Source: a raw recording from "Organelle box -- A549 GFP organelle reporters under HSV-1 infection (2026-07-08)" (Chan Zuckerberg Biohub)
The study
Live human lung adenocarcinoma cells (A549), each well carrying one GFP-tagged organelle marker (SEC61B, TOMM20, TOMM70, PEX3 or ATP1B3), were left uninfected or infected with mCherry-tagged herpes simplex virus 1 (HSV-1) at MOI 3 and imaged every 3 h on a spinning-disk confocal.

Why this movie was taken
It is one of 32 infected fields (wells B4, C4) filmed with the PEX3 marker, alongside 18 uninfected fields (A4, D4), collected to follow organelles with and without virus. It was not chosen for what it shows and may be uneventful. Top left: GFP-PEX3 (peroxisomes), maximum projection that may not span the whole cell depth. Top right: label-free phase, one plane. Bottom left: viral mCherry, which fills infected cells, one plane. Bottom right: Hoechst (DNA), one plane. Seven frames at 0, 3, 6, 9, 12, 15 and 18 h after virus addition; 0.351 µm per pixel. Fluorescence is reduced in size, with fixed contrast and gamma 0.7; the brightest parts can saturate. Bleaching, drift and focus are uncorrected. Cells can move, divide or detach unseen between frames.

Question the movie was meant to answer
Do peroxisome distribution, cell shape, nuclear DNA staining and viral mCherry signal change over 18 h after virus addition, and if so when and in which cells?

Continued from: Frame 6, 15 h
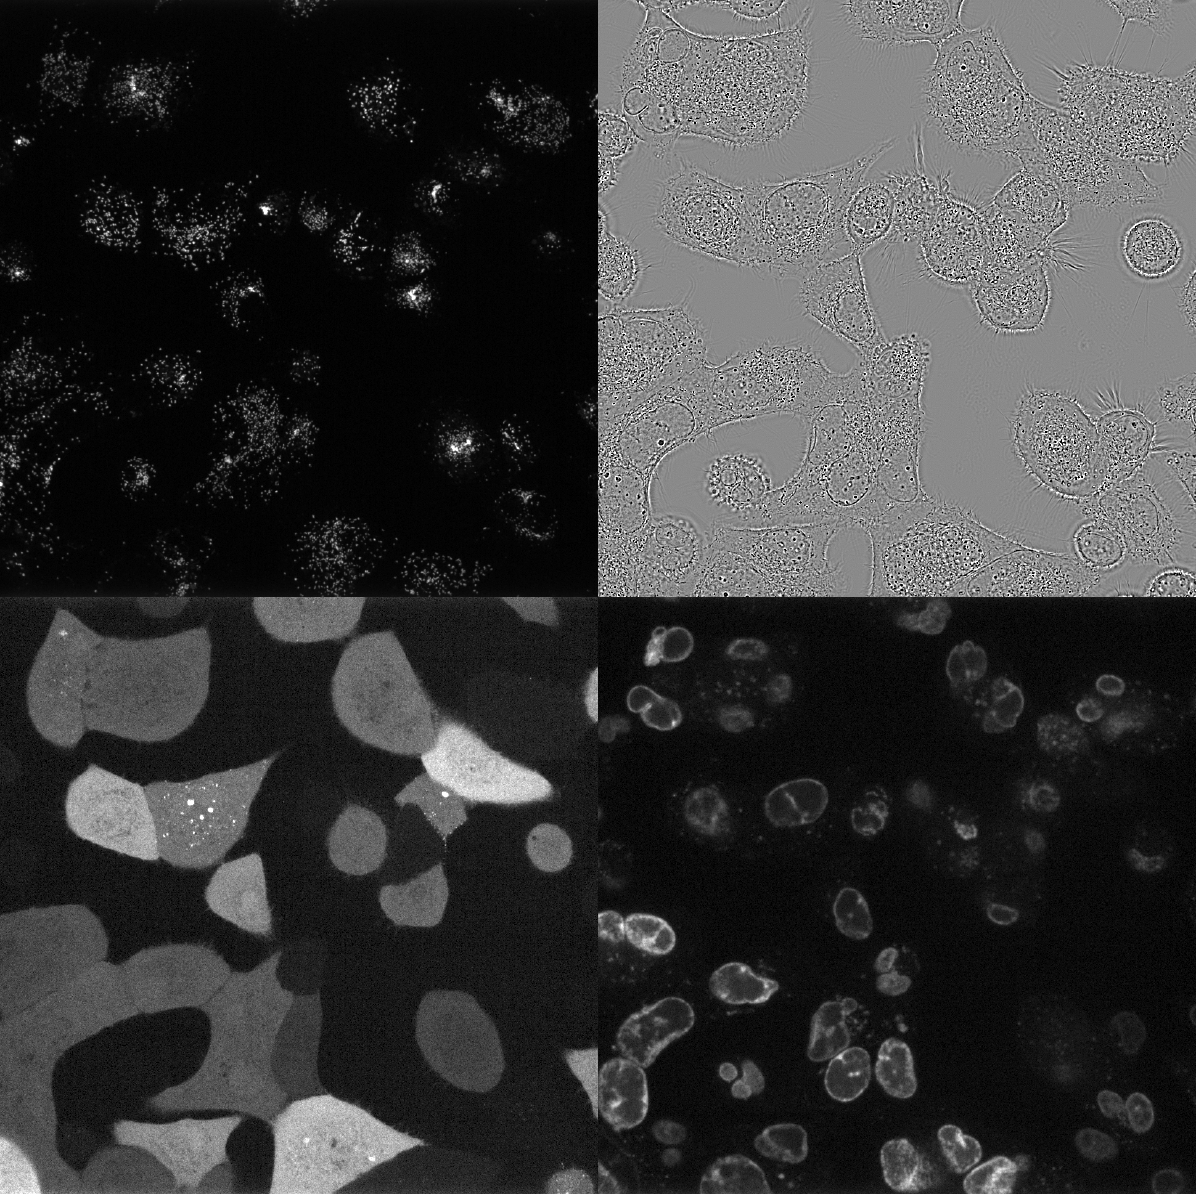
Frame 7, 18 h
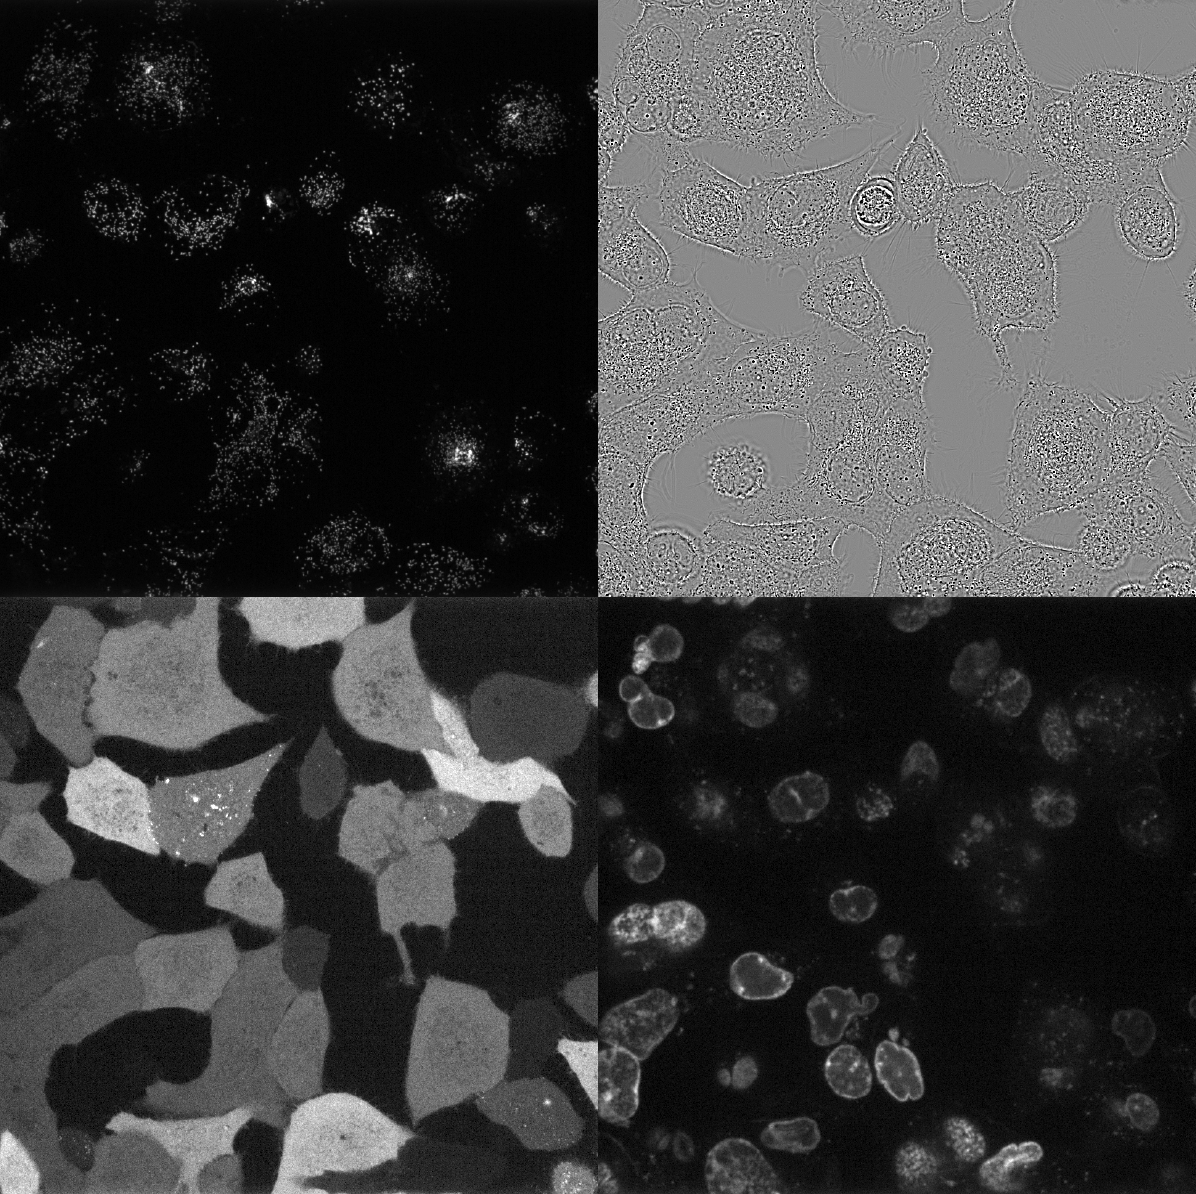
Viral expression now reaches almost 90% of the cell-covered area: most positive cells brighten, and late starters, including a spindle-shaped cell and the large multinucleate body beside the first bright pair, fill with mCherry. Yet infected cells re-spread, regaining angular edges and contacts, and empty area falls from about 25% to 19% of the field, so the earlier retraction was not a one-way step toward death. The shrunken granular cell stays dark, as does a small central cell that rounds up sharply around a tight peroxisome cluster.

The small cells in the centre merge into a granular mass. A nearly dark cell among brighter ones at 15 h now matches them, and few borders are clear. Virus-induced fusion is possible, but faint seams remain, so close packing or late expression could explain it.

In the punctate cell, dozens of foci persist, large ones now joined by irregular clumps, with some small ones lining the border with its bright neighbour, perhaps virus assemblies at the junction. Several rimmed nuclei turn speckled, suggesting further chromatin breakup, or optical sections grazing the peripheral chromatin.

Peroxisomes ring the nucleus in that pair but stay clustered in others, so no shared infected layout has emerged by 18 h. Resolvable PEX3 dots have partly recovered as cells re-spread, which favours crowding over loss of peroxisomes.

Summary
A549 cells, a nearly confluent motile sheet at 0 h, support HSV-1 infection that becomes visible on staggered schedules. No mCherry appears through 6 h, while one mitosis finishes by 3 h and cells keep crawling. Reporter-positive cells cover about 10% of the cell area at 9 h, half at 12 h, 70% at 15 h and nearly 90% at 18 h. Because MOI 3 should reach most cells at the start, uneven onset probably explains much of this wave, though spread could add the latest cells.

Chromatin reorganises early. Nuclear Hoechst falls about 63% by 6 h, well beyond uninfected fields, and rims already surround dark interiors in a few nuclei before any reporter is detectable. Rims mark several positive cells at 9 h, the lower sheet at 12 h and many nuclei at 15 h; some look speckled at 18 h. Expanding viral replication compartments probably displace host chromatin, as known for HSV-1 (PMC6832731). Retraction starts modestly by 6 h, opens wide gaps at 9 to 15 h and partly reverses by 18 h, so contraction is not simply death. Peroxisomes rearrange as cells change shape but reach no common layout.

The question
This movie, set beside three uninfected fields and two other infected ones, answers most of it. Viral mCherry clearly changes: absent at 0 to 6 h, sparse at 9 h, widespread by 12 h. Nuclear DNA staining clearly changes, from texture at 0 h to first rims at 6 h and many by 15 h. Hoechst dims in every field, but about twice as much or more with virus by 6 h, so bleaching is only part of it. Cell shape changes from 6 to 9 h in infected fields, while uninfected sheets close their gaps; virus in the culture is therefore the likely cause, although which individual retracting cells are infected is unknown before mCherry. Peroxisomes show no consistent layout linked to mCherry. Individual PEX3 dots dim only slightly more than in uninfected cells, so bleaching explains most of that. Resolvable dots fall about 40% between 6 and 12 h only in infected fields, then partly recover. Work in fibroblasts likewise found no obvious peroxisome relocation, apart from late clustering that rounding could explain (PMC7948757).

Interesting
1. Possible cell fusion. By 15 h two broad bodies with even mCherry and several nuclei occupy places where separate cells lay at 9 or 12 h, and a central cluster evens out by 18 h. HSV-1 glycoprotein variants can fuse cells into syncytia (PMC8472851), but the strain here is not given, and overlap, lobed nuclei or late expression fit too. Confidence is moderate for the two bodies, low for the central cluster. Test with membrane dye, frequent z-stacks and mixing of two cytoplasmic colours.

2. Fewer resolvable peroxisomes during contraction. PEX3 dots drop as cells round and partly return as they re-spread, in all three infected fields. Crowding or movement out of the imaged depth is likelier than destruction. Confidence is high for the drop, low for its cause. Test with full-depth stacks, a matrix marker and PEX3 blots.

3. Chromatin and shape change before the reporter. Nuclear rims and the first gaps precede detectable mCherry, so the reporter lags infection. Early viral gene products or replication could cause this. Confidence is high for the order, moderate for the cause. Test by tracking an immediate-early reporter with chromatin and actin markers, alongside UV-inactivated virus.

